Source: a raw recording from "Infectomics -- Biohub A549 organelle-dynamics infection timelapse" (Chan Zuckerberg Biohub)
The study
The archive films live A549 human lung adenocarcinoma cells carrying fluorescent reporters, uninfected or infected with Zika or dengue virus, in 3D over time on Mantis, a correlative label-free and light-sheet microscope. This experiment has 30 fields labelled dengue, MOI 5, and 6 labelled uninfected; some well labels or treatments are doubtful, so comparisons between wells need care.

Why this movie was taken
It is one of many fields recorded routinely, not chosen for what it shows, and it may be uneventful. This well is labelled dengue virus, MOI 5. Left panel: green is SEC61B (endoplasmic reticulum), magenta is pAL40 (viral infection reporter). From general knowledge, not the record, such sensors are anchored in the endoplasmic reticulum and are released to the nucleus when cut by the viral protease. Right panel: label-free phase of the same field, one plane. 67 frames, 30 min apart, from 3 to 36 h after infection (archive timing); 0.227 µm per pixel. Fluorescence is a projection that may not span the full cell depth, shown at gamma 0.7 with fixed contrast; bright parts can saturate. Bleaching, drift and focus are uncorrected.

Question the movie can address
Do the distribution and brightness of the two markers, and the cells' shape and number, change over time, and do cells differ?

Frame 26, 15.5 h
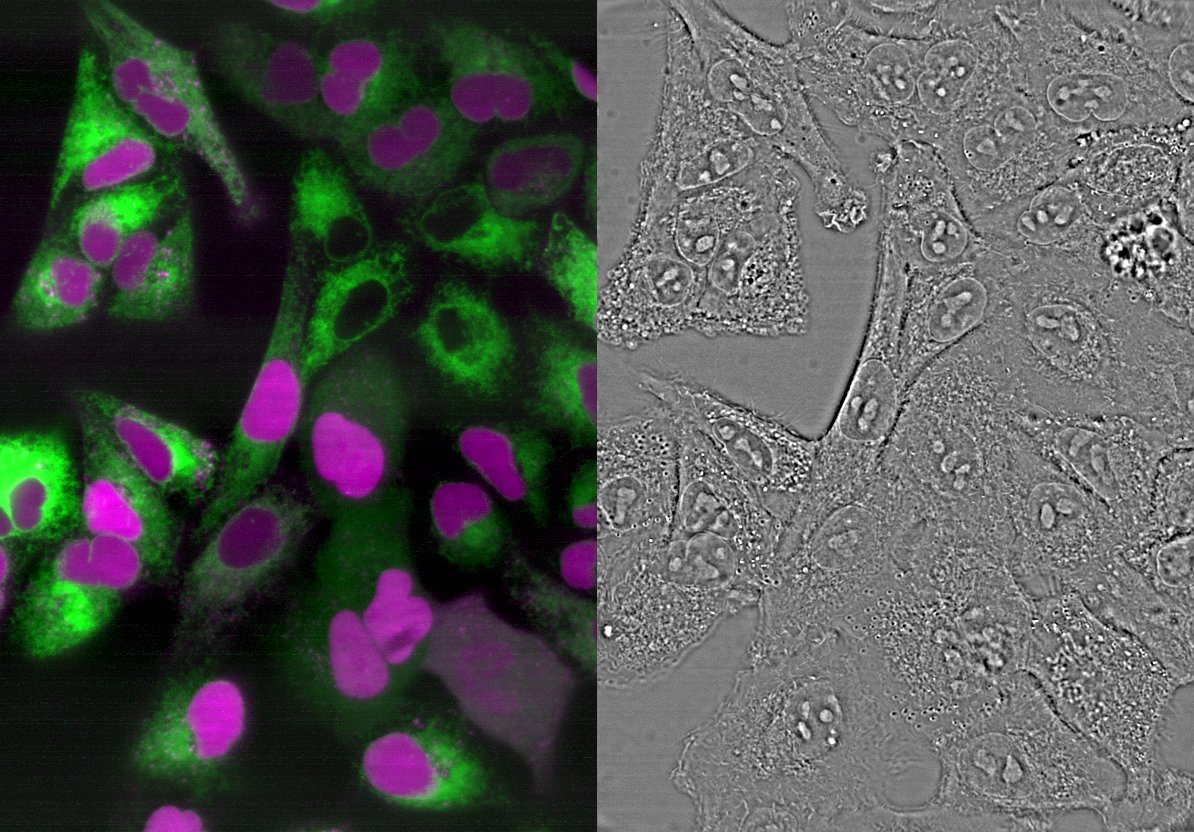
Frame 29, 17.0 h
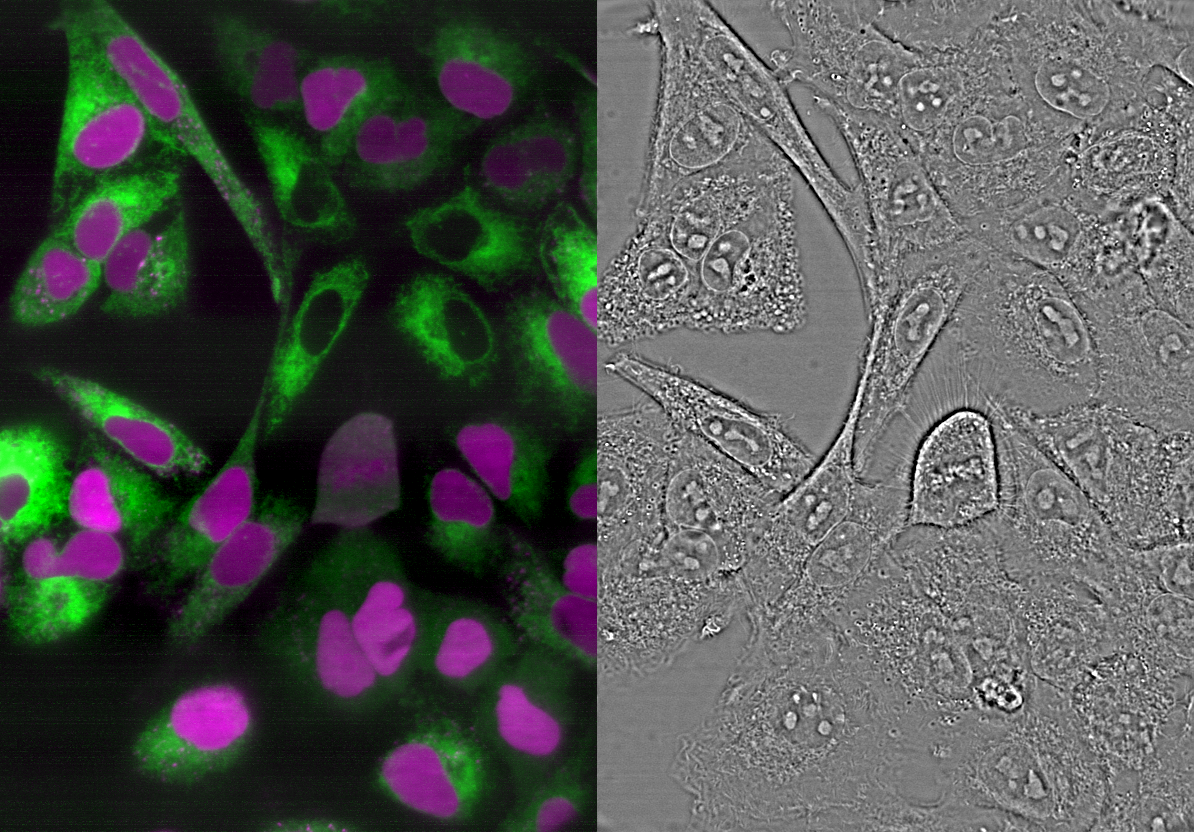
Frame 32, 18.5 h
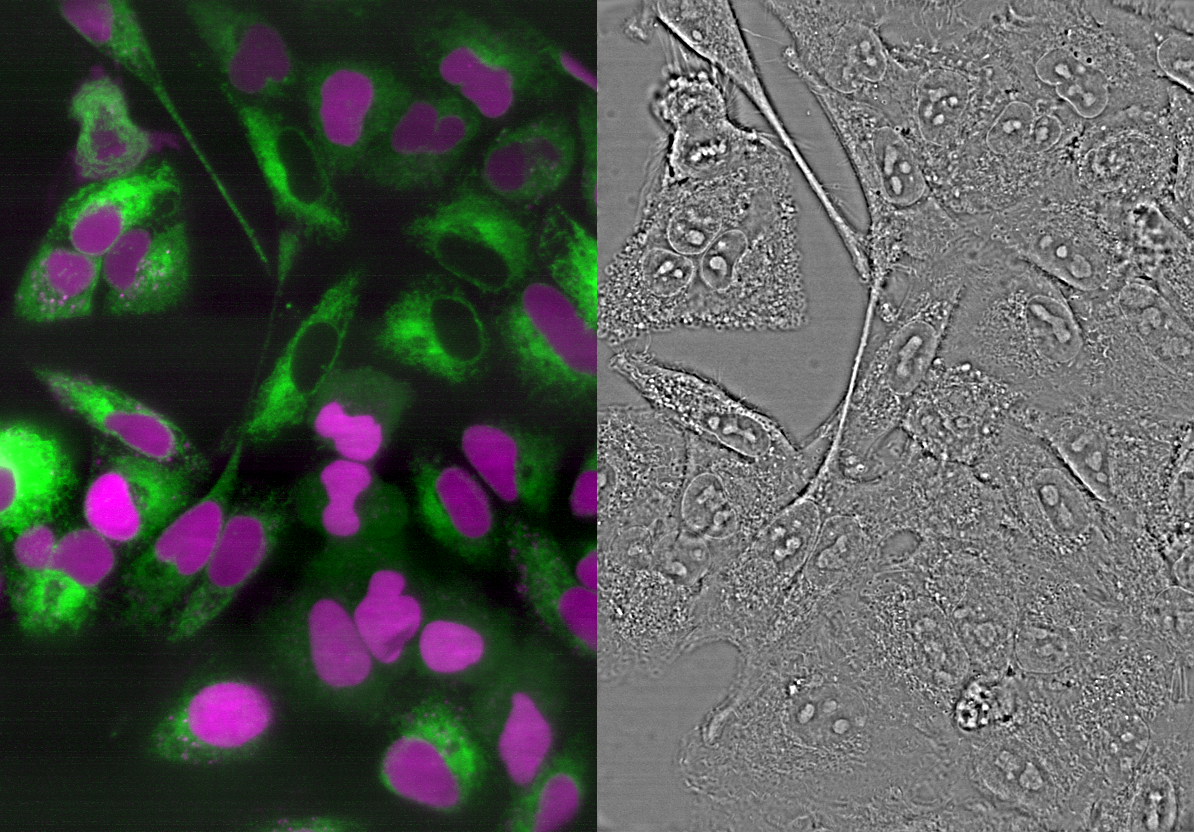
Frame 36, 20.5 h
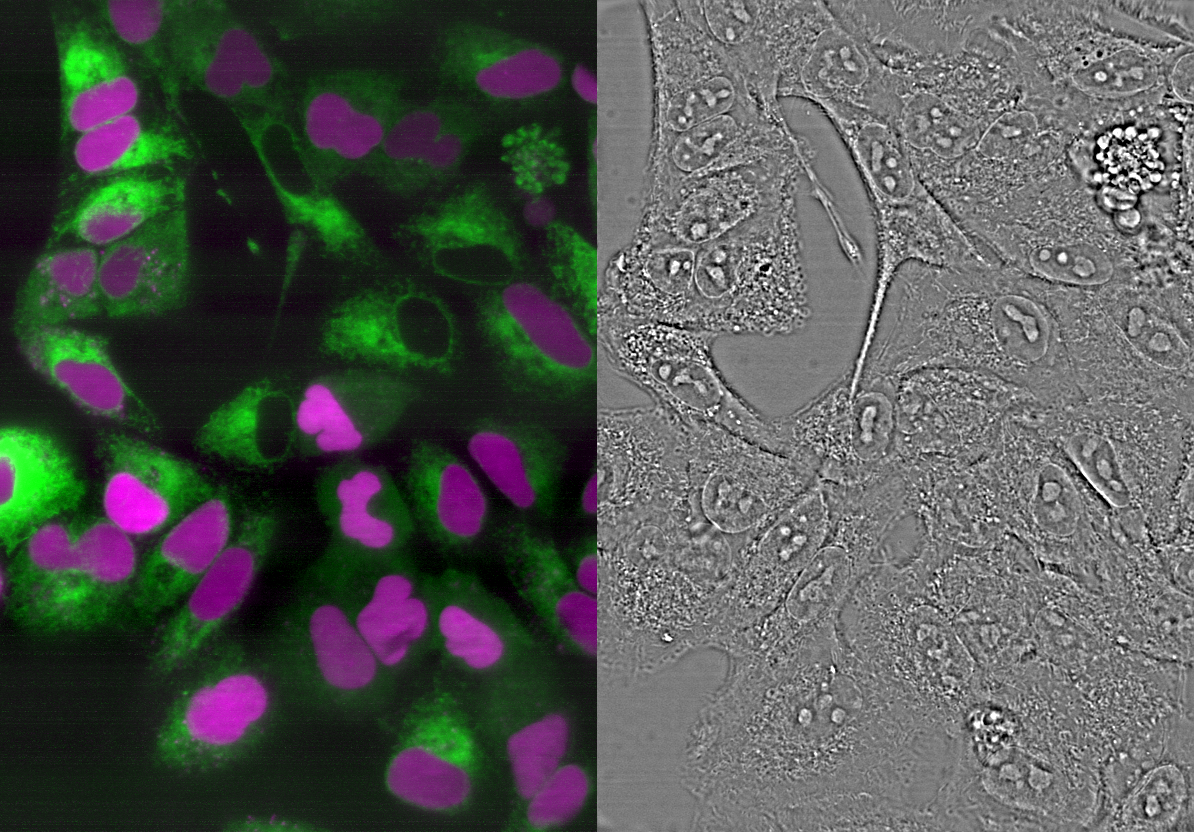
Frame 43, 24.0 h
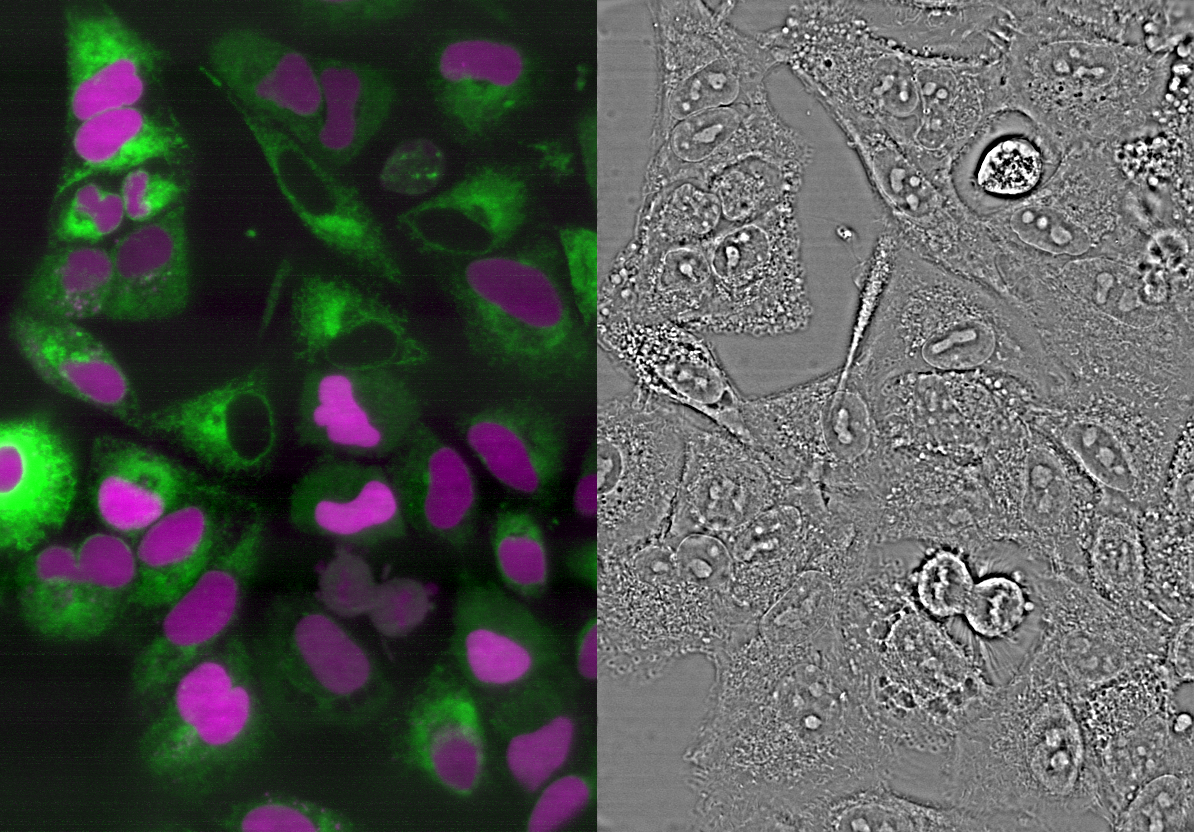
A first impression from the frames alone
Cells complete mitosis after strong pAL40 release. Seen: cells whose nuclei already hold most pAL40 round up, flood their cytoplasm with reporter around a central plate, and give two daughters that regain nuclear pAL40 within about an hour. This repeats in several lineages, some 6 h and some about 14 h after release. Established: a cleaved soluble fragment with a nuclear signal should behave this way, and flavivirus infection is often reported to disturb the cell cycle. Inference: if release reports protease, replication sites on the ER may be partitioned between daughters, spreading infection without new virions.

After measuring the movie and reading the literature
Some sensor-positive, probably infected cells still divide
In two dengue-labelled wells, at least eight human lung cells whose virus sensor had already moved into the nucleus still divided into two, and the daughters had the sensor in their nuclei again, usually within about an hour; infection of those cells was not tested.

Sensors of this kind are held on the ER until a viral protease cuts them, and the freed fragment then enters the nucleus. The first reader saw cells with nuclear sensor divide. That is confirmed. What was not tested comes first: nothing here shows viral protein or RNA in these cells, and no measurement can show replication sites being shared.

In the main movie I examined eight rounding events in cells with prior nuclear pAL40. Six clearly divide, one (E7) regains nuclear signal in lobed nuclei with cytokinesis unresolved, and one (E8) never divides and ends as debris. This is not a census, so it says that such cells can divide, not how often. D4 adds at least two divisions.

Five events were measured. Nuclear signal falls to about a third in mitosis in all five. Daughters reach 86-125% of the mother within 30-60 min in four; in E5 they reach only 67-74% at one hour and recover later. Summed nuclear signal is within 17% of the mother's in three, but lower then higher in E5 and 44% higher in E6; in D4a nuclear levels rise above the mother's. So reporter is inherited, but strict conservation is not shown. Fluorescence is a projection that may miss depth, and bright nuclei can saturate, so totals are weak. Neither can create the plates and paired cells in the separate phase channel. Delays from release are about 5-6, 6.5 and 14.5 h in the three lineages timed.

Mitosis by itself does not appear to free the sensor. By eye at least eight reporter-bearing cells divide in D2 and about three in C3 with nuclei staying dark. One D2 cell was measured, with nucleus near half its surround before division and in one daughter after; an intermediate frame gave the opposite profile, apparently from a misplaced seed (image). D2 may be uninfected, and C3 is labelled dengue yet shows no release, so labels do not settle infection.

The ordinary explanation suffices: a soluble, import-competent fragment spreads at envelope breakdown and is re-imported. The inference left is that at least eight sensor-positive, probably infected A549 cells were not arrested. Spread of infection by division remains untested, because inherited reporter alone would light both daughters.

The nearest paper opened, PMC5850402, has a similar Zika sensor in A549 and proposes using it for mitosis. Divisions in Zika-infected cultures have been filmed (PMC5180086) and dengue replicon lines are maintained in growing cells (PMC10889370). What is left as new is a direct view with a dengue-labelled sensor, which is expected. NS3 and dsRNA staining of tracked daughters would decide the rest.

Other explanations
1. Mitosis frees the reporter and falsely marks infection. Against: nuclei are bright before division; D2 and C3 divisions leave nuclei dark. About 3%.
2. Death, not mitosis. For: E8, 1 of 8 rounding events, did not divide. Against: phase plates or paired daughters that then spread in the 6 clear events. About 2% for those 6.
3. Focus, bleaching, projection or display. Field means in main go 138, 84, 86, 86, 78, 57 at f1, 15, 26, 40, 54, 67: a slow, uneven fall, not a one-cell reversible drop. Neighbours look steady by eye, not measured. A partial-depth projection of a rounded cell could change mitotic intensity and integrated totals, but cannot make a plate and two daughters in the separate phase channel. About 2% for the event; it does limit every mass comparison.
4. Released but uninfected cells, or another protease. Not excluded; needs NS3 or dsRNA staining. About 20%.
5. Active replication inherited by both daughters. Inherited soluble reporter is enough to light both. E5 and E6 totals exceed the mother's later, but saturation, projection depth and import of the cytoplasmic pool could do this.

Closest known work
Nearest: PMC5850402 (opened, passages read): ER-tethered Zika protease reporter in live A549; nuclear translocation from 8-9.5 h; proposes using it to study mitosis. Same logic and cell line; differs in virus, and the passages returned show no such divisions.
PMC9640912 (opened, passages read): dengue-cut ER-anchored NLS reporter in U2OS, no translocation in mock; no division described in passages returned.
PMC5180086 (opened, passages read): filmed normal and abnormal divisions in Zika-infected progenitor cultures; no per-cell protease sensor.
PMC10889370 (opened, passages read): Huh7 cells selected to harbour a dengue replicon, which implies that dividing cells keep replicating RNA; not imaged.
PMC5697845 (opened, word search): dengue protease sensor; nothing on division found.
Left as new: only a direct view of dengue-labelled, sensor-positive A549 cells dividing, with timing for three. Full texts were not read throughout.

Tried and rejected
Not run: division rate before vs after release (few events, cells cross the edges, no trustworthy uninfected match); NS3/dsRNA staining (impossible here); neighbour intensity traces; comparison of abnormal divisions with controls.
Rejected measurements: E1 in a check (wrong seeds; repeated). D2 f30 in a check gave a bright centre (270-293, falling to 124 outward), opposite to my reading; the seed appears to lie on bright perinuclear cytoplasm, since the a check image shows dark nuclei at f30, but I did not remeasure it. D4a integrated mother values (mask merged with a neighbour); D4a nuclear level rose, 293 -> 329/420 -> 496/579 an hour later, so it does not simply return to the mother's level. D4b first-daughter total at f37 (seed misplaced).
Not followed: one E3 daughter region shrinks and dims late in the movie (f62-67), possible death. Row C was not used as a clean control.

